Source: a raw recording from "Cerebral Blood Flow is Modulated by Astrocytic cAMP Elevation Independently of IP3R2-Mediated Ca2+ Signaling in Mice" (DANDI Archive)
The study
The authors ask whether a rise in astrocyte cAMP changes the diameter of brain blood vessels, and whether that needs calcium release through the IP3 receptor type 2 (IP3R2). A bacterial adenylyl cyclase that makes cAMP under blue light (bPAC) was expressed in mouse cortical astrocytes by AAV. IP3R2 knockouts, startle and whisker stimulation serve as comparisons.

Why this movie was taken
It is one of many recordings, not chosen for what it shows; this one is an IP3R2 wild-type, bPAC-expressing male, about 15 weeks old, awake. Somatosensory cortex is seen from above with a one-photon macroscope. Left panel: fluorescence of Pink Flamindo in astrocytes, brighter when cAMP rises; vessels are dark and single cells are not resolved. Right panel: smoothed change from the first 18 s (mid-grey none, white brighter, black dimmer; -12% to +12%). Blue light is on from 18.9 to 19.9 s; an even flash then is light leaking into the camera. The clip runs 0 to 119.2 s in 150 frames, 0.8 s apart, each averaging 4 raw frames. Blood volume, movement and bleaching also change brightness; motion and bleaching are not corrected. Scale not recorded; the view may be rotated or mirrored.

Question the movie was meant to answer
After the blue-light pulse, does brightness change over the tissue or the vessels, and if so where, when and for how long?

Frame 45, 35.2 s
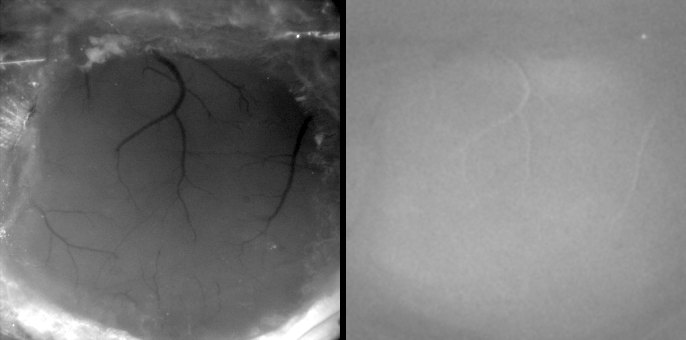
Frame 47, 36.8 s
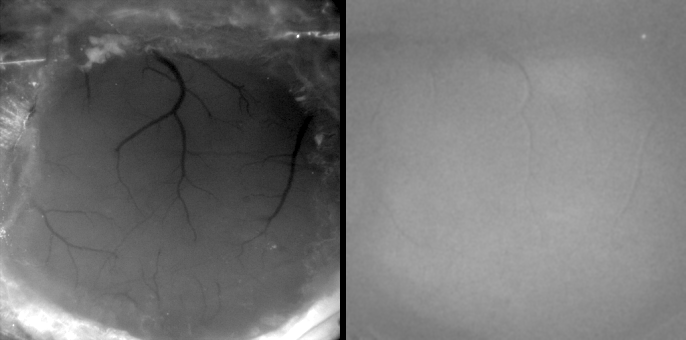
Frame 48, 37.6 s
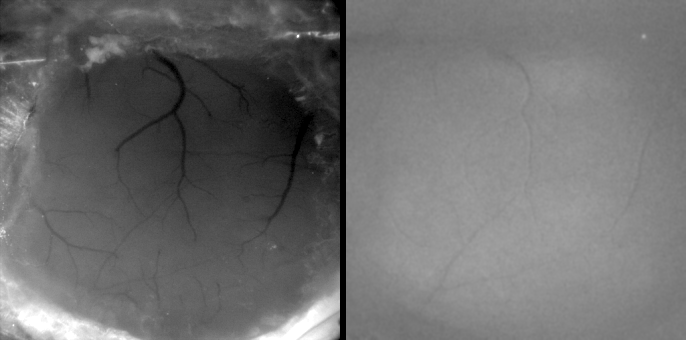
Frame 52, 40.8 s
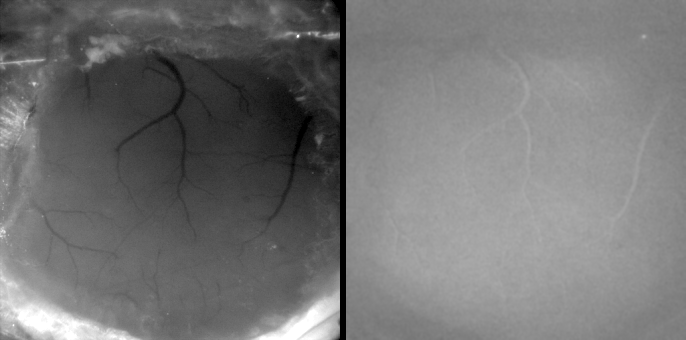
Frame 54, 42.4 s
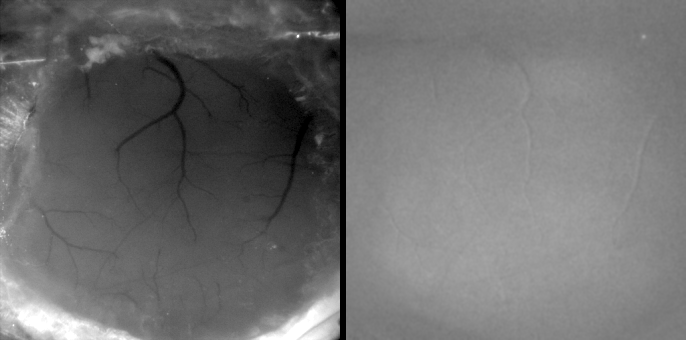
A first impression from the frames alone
The forked tree fills about 3 s after large-vessel paling events, most strongly while astrocyte cAMP is high. Large-vessel paling at 35.2 s comes before the forked tree's peak at 38.4 s, and paling at 46.4-47.2 s comes before its second peak at 50.4 s. That is a lag of about 3-4 s each time. A weaker darkening at 89.6 s follows the paling at 87.2 s, after the Pink Flamindo excess has gone. If the palings mark small movements, the filling would be movement- or arousal-evoked arteriolar dilation (inference), not a direct bPAC effect. The larger fillings fall while the cortical excess is present, so cAMP might raise the gain of an ordinary hyperaemic response. With two strong events and one weak one, chance or differing movement size could explain this equally well.

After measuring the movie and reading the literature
Faint brain vessels briefly darken; cause unresolved
In one recording of an awake mouse a faint, artery-like vessel tree on the brain surface clearly darkens for about one or two seconds, once strongly and twice weakly, but neither a fixed 3-second delay nor a boost by the astrocyte signal is supported, and whether the cause is oxygen-poor blood or brief widening cannot be decided.

The tests that would settle the cause cannot be run here: there is no breathing trace, second colour, movement record or resolved vessel width. The one available test of oxygen-poor blood in transit, artery before vein, succeeded in 1 of 3 movies and failed in the movie under study.

What is seen is real. A forked tree, faint at rest, darkens at 37.6-38.4 s, and weakly at 50.4 s and 89.6 s. The strongest event stands 8.7 robust SD below its running level; because the mask came from that event, the fair tests are the two weaker ones, at -4.6 and -3.9. Main-branch contrast goes from 1.29% to 2.19% and back to 1.44% in one frame. Sharpness and displacement do not jump. Averaging four raw frames blurs the timing to 0.8 s but could not draw a tree, which also appears in the unnormalised panel.

The proposed rule fails. Only 3 of 13 trunk palings are followed by a tree event, the largest have no sequel, and the match has p = 0.06-0.10. All three events do follow a paling, so the rule is weakened rather than disproved. In the same mouse's second trial, larger palings and a similar cortical rise bring 0 tree events. The cAMP gain rests on 3 events in 1 trial; in another wild type the event comes at 79 s, after the rise.

Similar darkening is clear in 2 of 5 other movies. In the knockout, 4 of 7 tree minima are followed one frame later by venous darkening, with held-out r = 0.71-0.73 at +0.8 s against 0.31-0.35 at zero. That suggests a pulse of darker blood crossing the cortex. But the main movie shows it in 0 of 6 minima, and the wild type rec_16130317 in 0 of 6, with veins paling instead. Across movies, veins lead tissue dimming in 4 of 6, which transit does not predict. A width rise of about 20% also fits dilation. I therefore lower desaturation to about 40% and place brief dilation or pressure distension level with it.

The nearest paper opened, PMC6893036, already shows pial arterial oxygen following breathing in awake mice, and PMC12119086 shows blood absorption altering fluorescence by about 1%. What is left is a modest new case in a red astrocyte sensor, cause unproven. The source paper could not be read (a check is its record only). Two-colour reflectance with breathing recorded, in mice with and without bPAC, would decide.

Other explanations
1. Brief arterial dilation or pressure distension (about 40%, no worse than the leading one). FOR: tissue dimming; small width rise; veins pale while arteries darken over f97-101 in rec_16130317; veins leading tissue in 4 of 6 movies suggests pressure or volume changes (inference). AGAINST: most contrast lost within 0.8 s (general knowledge says arterioles relax more slowly); the delayed venous darkening in rec_16130302. Width is near the resolution limit, so untested.
2. The first reader's dilation 3-4 s after trunk paling (about 8%). FOR: all three tree events do follow a paling, p = 0.06-0.10. AGAINST: 10 of 13 palings have no sequel; two larger palings in rec_16130273 have none.
3. Astrocyte cAMP raises the gain (about 4%). FOR: declining sizes over 3 events in 1 trial. AGAINST: 0 events in the same animal's second trial with a similar rise; rec_16130317's event is at 79 s, after the rise has gone; rec_16130302 has a weaker one at 108 s (f136). No control without bPAC was available.
4. Focus, motion or display artefact (about 5%). AGAINST: sharpness and displacement ordinary at the events; the same tree recurs in place. Slow drift does explain the paired bright and dark trunk edges.
Remaining about 3%: other, e.g. haematocrit changes.

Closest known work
NEAREST: PMC6893036 (opened, passages): awake head-fixed mice; pial arterial oxygen follows breathing-rate changes lasting a few seconds and oscillates with single breaths. Same: awake cortex, fast arterial fluctuations. Differs: oxygen and breathing measured directly; no astrocyte sensor. What is left as new here is only that a similar-looking event is seen as a shadow in a red astrocyte sensor movie, with cause unproven.
PMC12424765 (opened, passages): mice in room air desaturate spontaneously, mostly without preceding apnoea. Differs: peripheral oximetry.
PMC12119086 (opened, passages): blood volume and oxygenation changes alter fluorescence in behaving mice, about 1% at locomotion onset. Same: absorption effect of similar size. Differs: mainly two-photon GFP; no such arterial events in the passages read.
PMC10487464 (opened, passages): awake macroscope imaging of pial vessels, 560/40 excitation, 630/75 emission, spontaneous arteriole diameter dynamics. Differs: labelled plasma, no cAMP. That this movie used the same filters is inference.
PMC5544736 (not opened, abstract): Pink Flamindo excitation 567 nm, emission 590 nm.

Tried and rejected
Whole-frame phase correlation gave nearly zero shifts, probably locked to fixed pattern, so it was replaced by local gradient fits. Automatic ridge scoring also picked up vein darkening and first-frame effects; events were checked by eye. Artery masks in rec_16130299 and rec_16130312 were poor. The rec_16130317 mask included vein flanks, so r = -0.89 is not relied on. No travelling front along the branch at 0.8 s resolution. A mask-free lead/lag map was added to test whether arteries generally lead tissue and veins lag: arteries lead in several movies, but so do veins in 4 of 6, so a general transit was rejected. Most rec_16130302 minima are weak (-2.1 to -3.8 robust SD), and which ones count depends slightly on the mask: 3 of 6 with the f48 mask show venous darkening beyond -2 one frame later, 4 of 7 with the f66 mask.

